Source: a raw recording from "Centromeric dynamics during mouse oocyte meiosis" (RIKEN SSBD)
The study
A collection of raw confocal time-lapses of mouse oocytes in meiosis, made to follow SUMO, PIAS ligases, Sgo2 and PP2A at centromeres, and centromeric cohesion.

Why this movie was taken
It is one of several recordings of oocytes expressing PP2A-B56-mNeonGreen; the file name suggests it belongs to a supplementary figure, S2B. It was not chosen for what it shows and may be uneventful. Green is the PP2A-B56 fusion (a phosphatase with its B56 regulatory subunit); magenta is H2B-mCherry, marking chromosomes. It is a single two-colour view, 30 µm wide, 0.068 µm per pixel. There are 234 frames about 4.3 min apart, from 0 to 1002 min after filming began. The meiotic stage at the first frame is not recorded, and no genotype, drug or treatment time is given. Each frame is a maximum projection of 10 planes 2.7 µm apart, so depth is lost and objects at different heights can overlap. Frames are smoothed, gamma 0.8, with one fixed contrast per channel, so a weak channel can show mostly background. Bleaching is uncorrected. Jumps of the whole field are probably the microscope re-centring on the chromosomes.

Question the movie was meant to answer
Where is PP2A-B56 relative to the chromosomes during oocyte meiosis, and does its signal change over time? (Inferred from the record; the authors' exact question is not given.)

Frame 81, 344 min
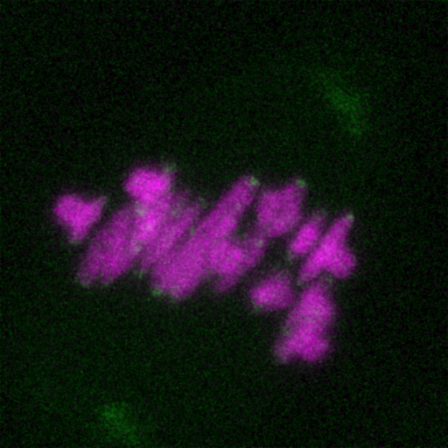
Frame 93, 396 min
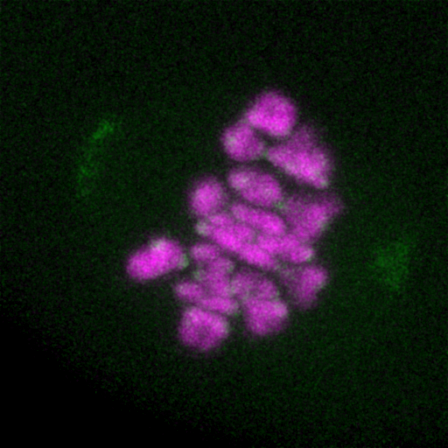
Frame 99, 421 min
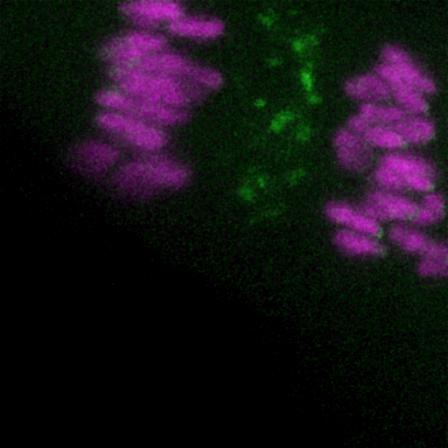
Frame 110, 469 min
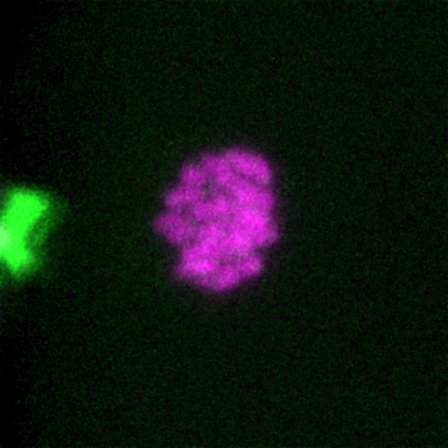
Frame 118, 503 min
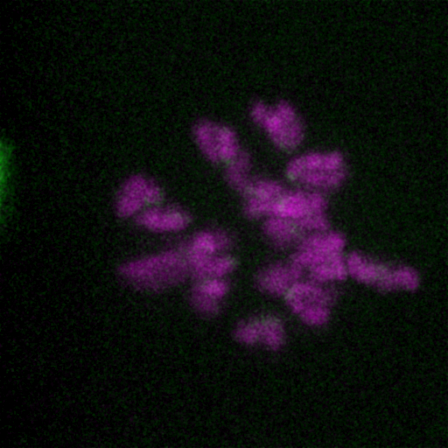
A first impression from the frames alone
PP2A-B56 enters the anaphase midzone as many separate puncta, not as fibres or an even band. Seen: at 421 min dozens of small PP2A-B56 puncta fill the gap between the parting homologues, in one irregular strip. At 426 min they occupy a wider zone, with clusters near both chromosome-facing sides and in between. They are brighter than any chromosomal focus and become a compact striped band by 439 min. Known: B56 can bind KIF4A at central spindles in other cells. Inference: the puncta may be separate antiparallel microtubule overlaps seeded before constriction bundles them. They could also be material released from chromosomes, or overexpressed fusion condensing on microtubules. The background does not predict the punctate start or its appearance within about one 4.3 min interval.

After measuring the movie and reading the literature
Phosphatase first marks dividing egg's midzone as dots
In both of the two mouse eggs that could be checked, a tagged phosphatase appeared as dozens of separate dots between the parting chromosomes of the first meiotic division, within one or two filming intervals (about 4 to 9 minutes), and the dots then merged into one compact band or disc; what the dots are attached to was not tested.

The observation is real in 2 of 2 oocytes where anaphase I could be seen. In L1 the tagged phosphatase sits as weak foci on chromosomes until the homologues part. Spots off the chromosomes number 0-4 in each of 39 frames up to the first parting frame, then 23, 31, 53 and 41. In L13, seen obliquely, there are none in 33 frames, then 2, 13, 21, 31 and 24. In both the dots merge within about 20-25 min into a compact band or disc. L5 and L6 lost the oocyte before anaphase.

What could not be tested comes first among the limits: there is no microtubule, PRC1 or Kif4 channel, no variation of expression and no pulse label. Structure and cause are therefore inferred. The best reading, about 65%, is recruitment to many separate central-spindle bundles that then gather. It fits a KIF4A-B56 complex reported at the mitotic central spindle, and KIF4A arriving about 4 min after anaphase onset in human cells, where PRC1 overlaps compact.

Several measurements go against parts of this. Dots are not lengthened along the spindle; in L1 they are slightly longer across it, which micrometre-long overlaps lying in the image plane would not give. A rod in L13 shows that fibres are not wholly absent. The brightest dots outshine every chromosomal focus in L1, but not at first in L13, and the median dot in L1 does not. Far cytoplasm held 18 and 11 loose-threshold spots just before onset, although few pass the strict threshold. At first appearance the midzone signal is smaller than the chromosomal total, and foci on L1 chromosomes fade as dots rise, so release from centromeres may contribute; later midzone signal exceeds that total in both oocytes. Metaphase is a weak control because chromosomes fill the spindle centre.

Maximum projection of planes 2.7 um apart cannot create the dots, which appear abruptly from a near-zero count, but it can create the apparent widening: a tilted contracting disc of bundles fits frames 100-104, though not clipped frame 99. It also makes intensity comparisons weak. Saturation affects the later band, not the dots.

The likely source, Ding et al. 2018, was not available, and Fig S2B may show this. The nearest paper opened is PMC7108865: B56 at the mitotic central spindle is known. What remains is its dotted first appearance and gathering in mouse oocyte anaphase I, in two oocytes: a new case of a known kind, of moderate interest.

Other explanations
1. Overexpressed fusion condensing on or near microtubules (about 15-20%). For: a tagged fusion, round dots, no axial lengthening. Against: orderly gathering in 2 of 2, few or no such dots in cytoplasm before anaphase. Weak control: in metaphase the spindle centre is filled by chromosomes, so absence there says little. Expression level not varied.
2. Material released from centromeres (about 15% as main source; contribution not excluded). For: L1 on-chromosome foci fall 19, 6, 2, 1 at f98-101 as dots rise, and at first appearance midzone signal is below total chromosomal signal (508 and 531 k at f99-100 against 655 k at f98; L13 316 k at f104 against 517 k at f102). Against: later it exceeds it (L1 1094 k at f101; L13 803 k at f106). These are maximum projections with regions of unequal size, some cut by the field edge, so this comparison is weak. L13 on-chromosome counts do not fall at f104-107, but are confounded by overlap.
3. Oblique projection of a disc: about 60% that it explains much of the apparent widening and the clusters on both sides. Short/long ratio is 0.62, 0.59, 0.55, 0.49, 0.53 at f100-104, as for a tilted contracting disc. Against: 0.37 at f99 (clipped), and the projected chromosome gap also widens from about 7 to 11 um. It does not make the dots.
4. Noise, scaling or H2B bleed-through as the source of the dots (<1%): no H2B signal lies at the dots in L1 and both oocytes show an abrupt rise from 0-4.

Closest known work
Nearest opened: PMC7108865 (passages): KIF4A binds PP2A-B56 off chromosomes, and cites Bastos 2014 for the KIF4A-PP2A-B56 complex at the anaphase central spindle. Same: B56 at the anaphase central spindle. Differs: mitotic cultured cells; no dotted first stage in the passages read. Left as new: the dotted first appearance and its gathering, in mouse oocyte anaphase I, n = 2. Bastos 2014 was searched for, not returned, not opened, and could show dots.
PMC8500333 (opened, passages): PRC1 overlaps compact, KIF4A about 4 min after onset; mitosis, no B56.
PMC6616649 (opened, passages): PRC1 and KIF4A form midzone-like bundles in vitro; no B56.
PMC5268449 (opened, passages): Kif4 in mouse oocytes at microtubules and kinetochores; no B56 or anaphase I dots in passages read.
PMC7072534 (opened, passages) and PMC12357305 (opened, passages): PP2A-B56 reviews; oocyte passages concern centromere and kinetochore pools; the second suggests KIF4A draws B56 to the central spindle in anaphase.
PMC7341875 (opened, passages): mouse oocyte midzone motion, no B56. PMC6398977 (opened, passages): B56 isoforms, no midzone hit. PMC12436617 (opened, passages): Aurora B/C at the oocyte midzone.

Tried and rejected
An adaptive spot threshold gave 249 spots at L1 frame 99, many in dark background outside the oocyte; replaced by fixed thresholds. Negative DoG peaks were tried as a noise null but failed inside the midzone, where dips lie between real dots (147 at f101). L13 on-chromosome counts after f103 were not used to test transfer because dots overlie chromosomes. One script crashed. Two bands near the chromosomes as the cause of widening was not kept: an oblique disc fits as well. My first draft misstated the number of later frames checked, and omitted the f97-98 cytoplasm counts, the L13 brightness result and the direction of lengthening; these are now included, and the probabilities of overlap and of Kif4 are lowered.

